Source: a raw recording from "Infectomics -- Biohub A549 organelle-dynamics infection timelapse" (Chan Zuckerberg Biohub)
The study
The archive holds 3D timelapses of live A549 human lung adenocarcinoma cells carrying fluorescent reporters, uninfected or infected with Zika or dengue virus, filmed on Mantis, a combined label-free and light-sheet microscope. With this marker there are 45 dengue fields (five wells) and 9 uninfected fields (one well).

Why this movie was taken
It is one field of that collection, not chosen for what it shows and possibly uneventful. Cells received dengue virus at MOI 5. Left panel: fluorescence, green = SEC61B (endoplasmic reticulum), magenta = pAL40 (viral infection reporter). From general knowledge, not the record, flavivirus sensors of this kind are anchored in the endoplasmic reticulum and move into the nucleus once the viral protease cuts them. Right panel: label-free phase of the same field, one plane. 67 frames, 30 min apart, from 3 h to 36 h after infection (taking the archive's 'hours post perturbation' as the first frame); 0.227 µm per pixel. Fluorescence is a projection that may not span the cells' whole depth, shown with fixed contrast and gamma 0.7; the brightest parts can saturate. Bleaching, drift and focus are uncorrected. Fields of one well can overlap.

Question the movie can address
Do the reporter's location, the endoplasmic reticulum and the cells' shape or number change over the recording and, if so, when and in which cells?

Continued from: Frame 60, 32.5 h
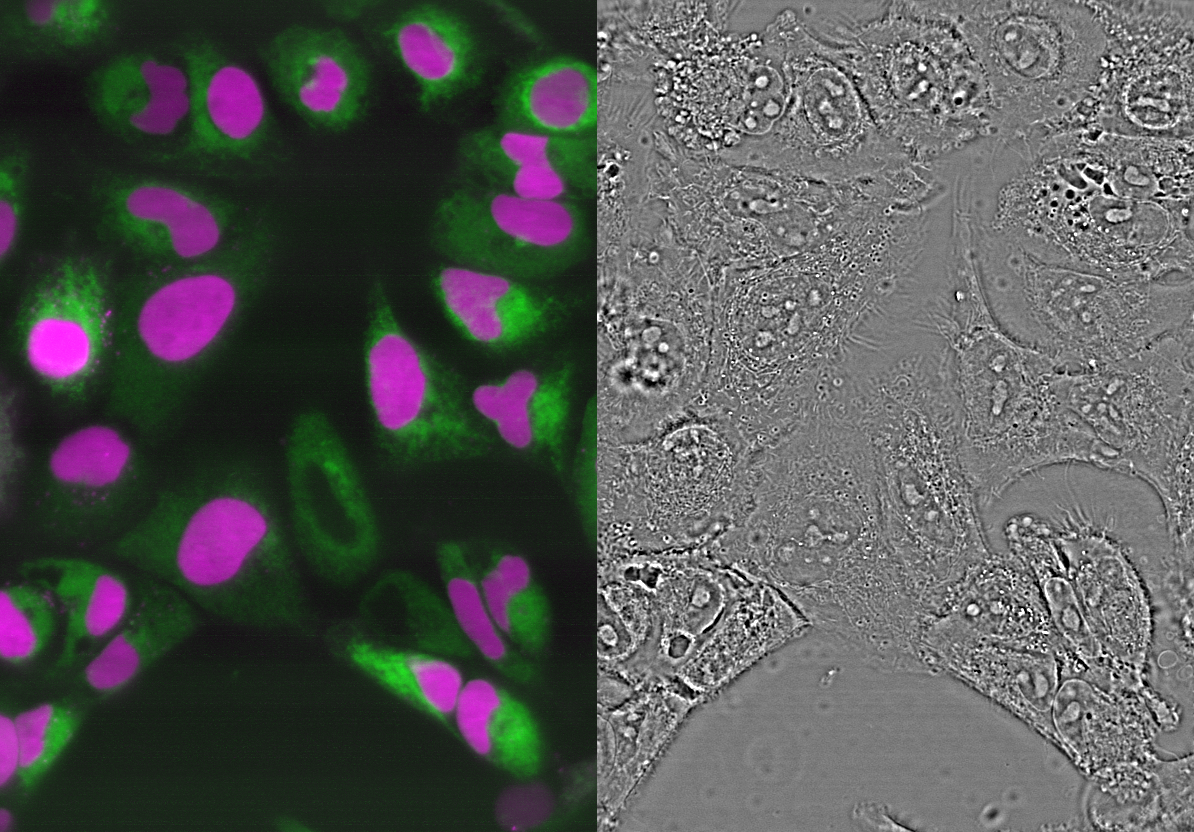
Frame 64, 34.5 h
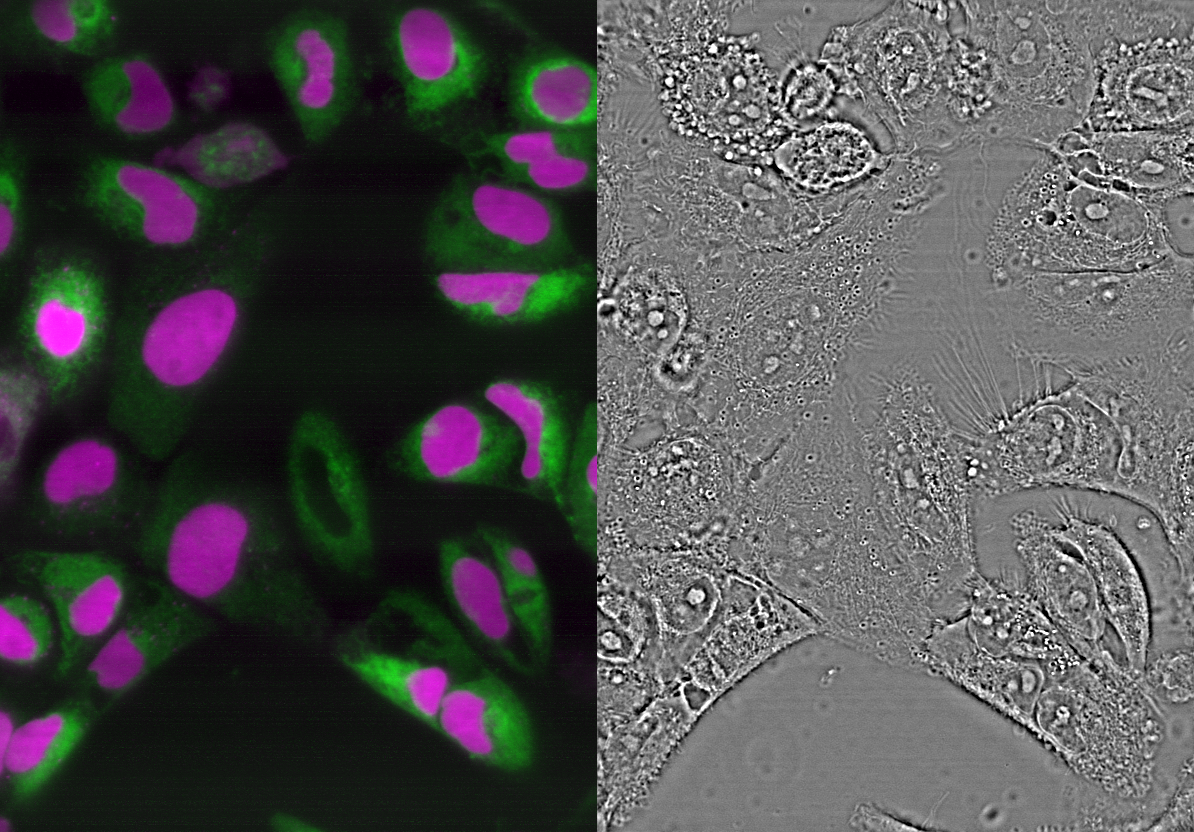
An upper-left cell abruptly disperses its nuclear reporter pool as it appears to enter mitosis, and this time refilling is slow. Its nucleus is full at 33 h; by 33.5 h the cell has rounded, with dim reporter spread throughout and SEC61B clumped inside. At 34 h it is a smooth sphere, unlike the collapsed, blebbed dying cells, and at 34.5 h it has become two bodies, one smaller, both still holding diffuse reporter. A prolonged, probably unequal division fits best, since earlier mitoses refilled compact daughter nuclei within about 30 min; a failed mitosis is not excluded until nuclei reform.

The two recent daughters' misshapen nuclei do not recover. One flattens into a band and the three-lobed one narrows into a crescent, both against heaped SEC61B, suggesting that local force or crowding after mitosis keeps reshaping them. Their spindle-shaped neighbour withdraws its tail between 34 and 34.5 h, leaving retraction fibres, and its nucleus rounds without losing reporter. Many holes in the upper-right group disappear, so if vacuoles, they were partly reversible. The SEC61B-rich daughter's nucleus stays dark.

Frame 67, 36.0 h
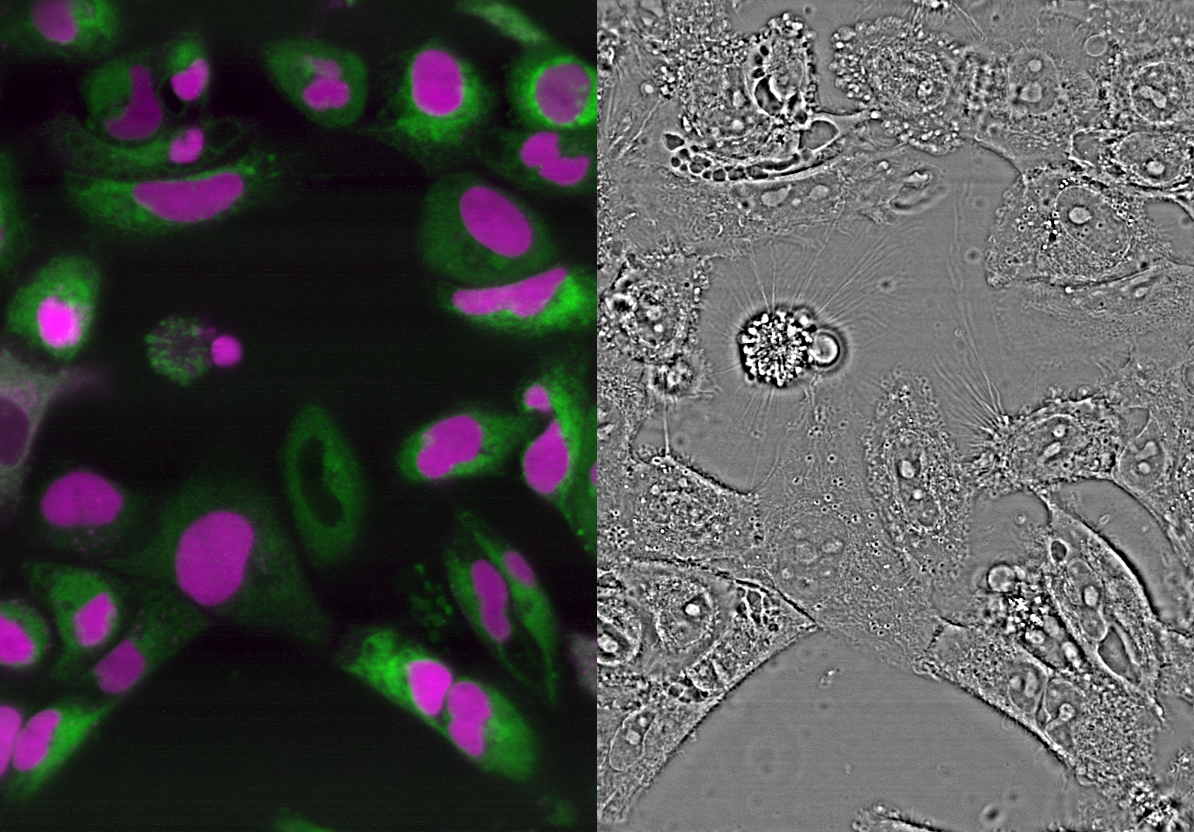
Two more cells die as the recording ends. The large, flat upper daughter of the large central cell keeps a smooth, full nucleus through 35 h. By 35.5 h it has collapsed into blebs and lost nearly all its reporter; by 36 h it is a granular SEC61B sphere with reporter trapped in one bleb, ringed by retraction fibres. This looks like apoptosis, and it comes hours after this cell's crescent nucleus had recovered, so the deformation did not lead straight to death. In the lower-right cluster, one of the two SEC61B-rich, reporter-poor daughters collapses by 35 h while its sister survives. Its nucleus had stayed dark, but with so little reporter that shows only that death need not be preceded by a visible signal, not that infection was absent. Uninfected fields show no such deaths, which favours viral toxicity.

The slow upper-left division finishes: both bodies hold compact, reporter-filled nuclei at 35 h, about an hour later than in earlier mitoses.

The crescent nucleus pinches into two parts, rejoins at 35.5 h and separates again, so the constriction varies. A left-edge cell still keeps most reporter in its cytoplasm, so release is not universal at 36 h.

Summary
Dengue makes and cuts its polyprotein at the ER. If pAL40 is a typical ER-anchored sensor, viral protease cuts it loose to enter the nucleus. At 3 h A549 nuclei were dark and reporter lay in cytoplasmic haze and puncta. Some nuclei began filling by 7.5 h and most were filled by 14 h, with laggards following hours later, as expected if protease builds up unevenly; early sister cells kept step while touching neighbours differed. The cells kept dividing: from 10 h, mitosis repeatedly dispersed the nuclear pool, and daughters usually refilled within about 30 min, best explained by re-import of fragment already cut. From 18 h many nuclei became lobed or crescent-shaped around SEC61B-rich cytoplasm, and several later recovered. Deaths became clear at 24–26 h and continued at 29 h and 35–36 h, while other cells divided as late as 32–35 h. The ER stayed largely reticular, crowding and relaxing beside nuclei. In two uninfected fields nuclei stayed dark to 36 h and no deaths were seen, while a second dengue well also filled its nuclei and lost cells, so infection, rather than leakage or rising expression, drives reporter release.

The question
Largely answered for the reporter. Its location clearly changes with infection: compare dark nuclei at 3 h with filled ones at 14 h. A related sensor starts moving at about 8 h after dengue infection (PMC9640912). Exceptions are the SEC61B-rich, reporter-poor daughters, which never brighten in the nucleus, and a left-edge cell still mostly cytoplasmic at 36 h. ER organisation changes locally, beside indented nuclei (21–27.5 h) and in dying cells (36 h), without general collapse; typical SEC61B brightness falls in infected and uninfected fields alike, so no ER expansion shows, although bleaching could hide some. Cells round, divide, retract and respread throughout. Cell number rises early through division and arrival, then division and death overlap; movement across the field edge prevents a true count. Death is probably infection-linked, but the controls are one well. Nuclear indentation is not specific to infection, since uninfected cells show it too; whether infection makes it commoner is unanswered. Saturation hides further nuclear accumulation.

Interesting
1. Mitosis resets reporter location without erasing its history (10–11 h, 17–18 h). Daughters may therefore look newly positive because of cleavage in the mother. I am fairly confident of re-import. Inhibiting protease just before division should leave refilling intact; photobleaching the mother's pool should weaken it if the fragment is old.

2. Nuclei deform reversibly around clustered ER and puncta: a crescent at 24 h is a smooth oval by 29.5 h. Uninfected cells also indent around ER and puncta, one of them just before mitosis, so centrosomal or cytoskeletal force is a good candidate. Perinuclear viral ER compartments, known in dengue (PMC10754076), could add to it. Labelling microtubules, centrosomes, lamin and viral NS3, with brief nocodazole or dynein inhibition in infected and uninfected cells, would test it.

3. Reporter timing runs in families, but death does not follow it closely. Two early sister pairs filled at different times yet each pair together (7.5–14 h). In contrast, bright sisters die about three hours apart (26 and 29 h), one SEC61B-rich daughter dies by 35 h while its sister survives, and many bright cells live on. Stress responses may set the timing, but the sample is small. Tracking many lineages with caspase and viral RNA reporters could separate inherited viral load from sensitivity.

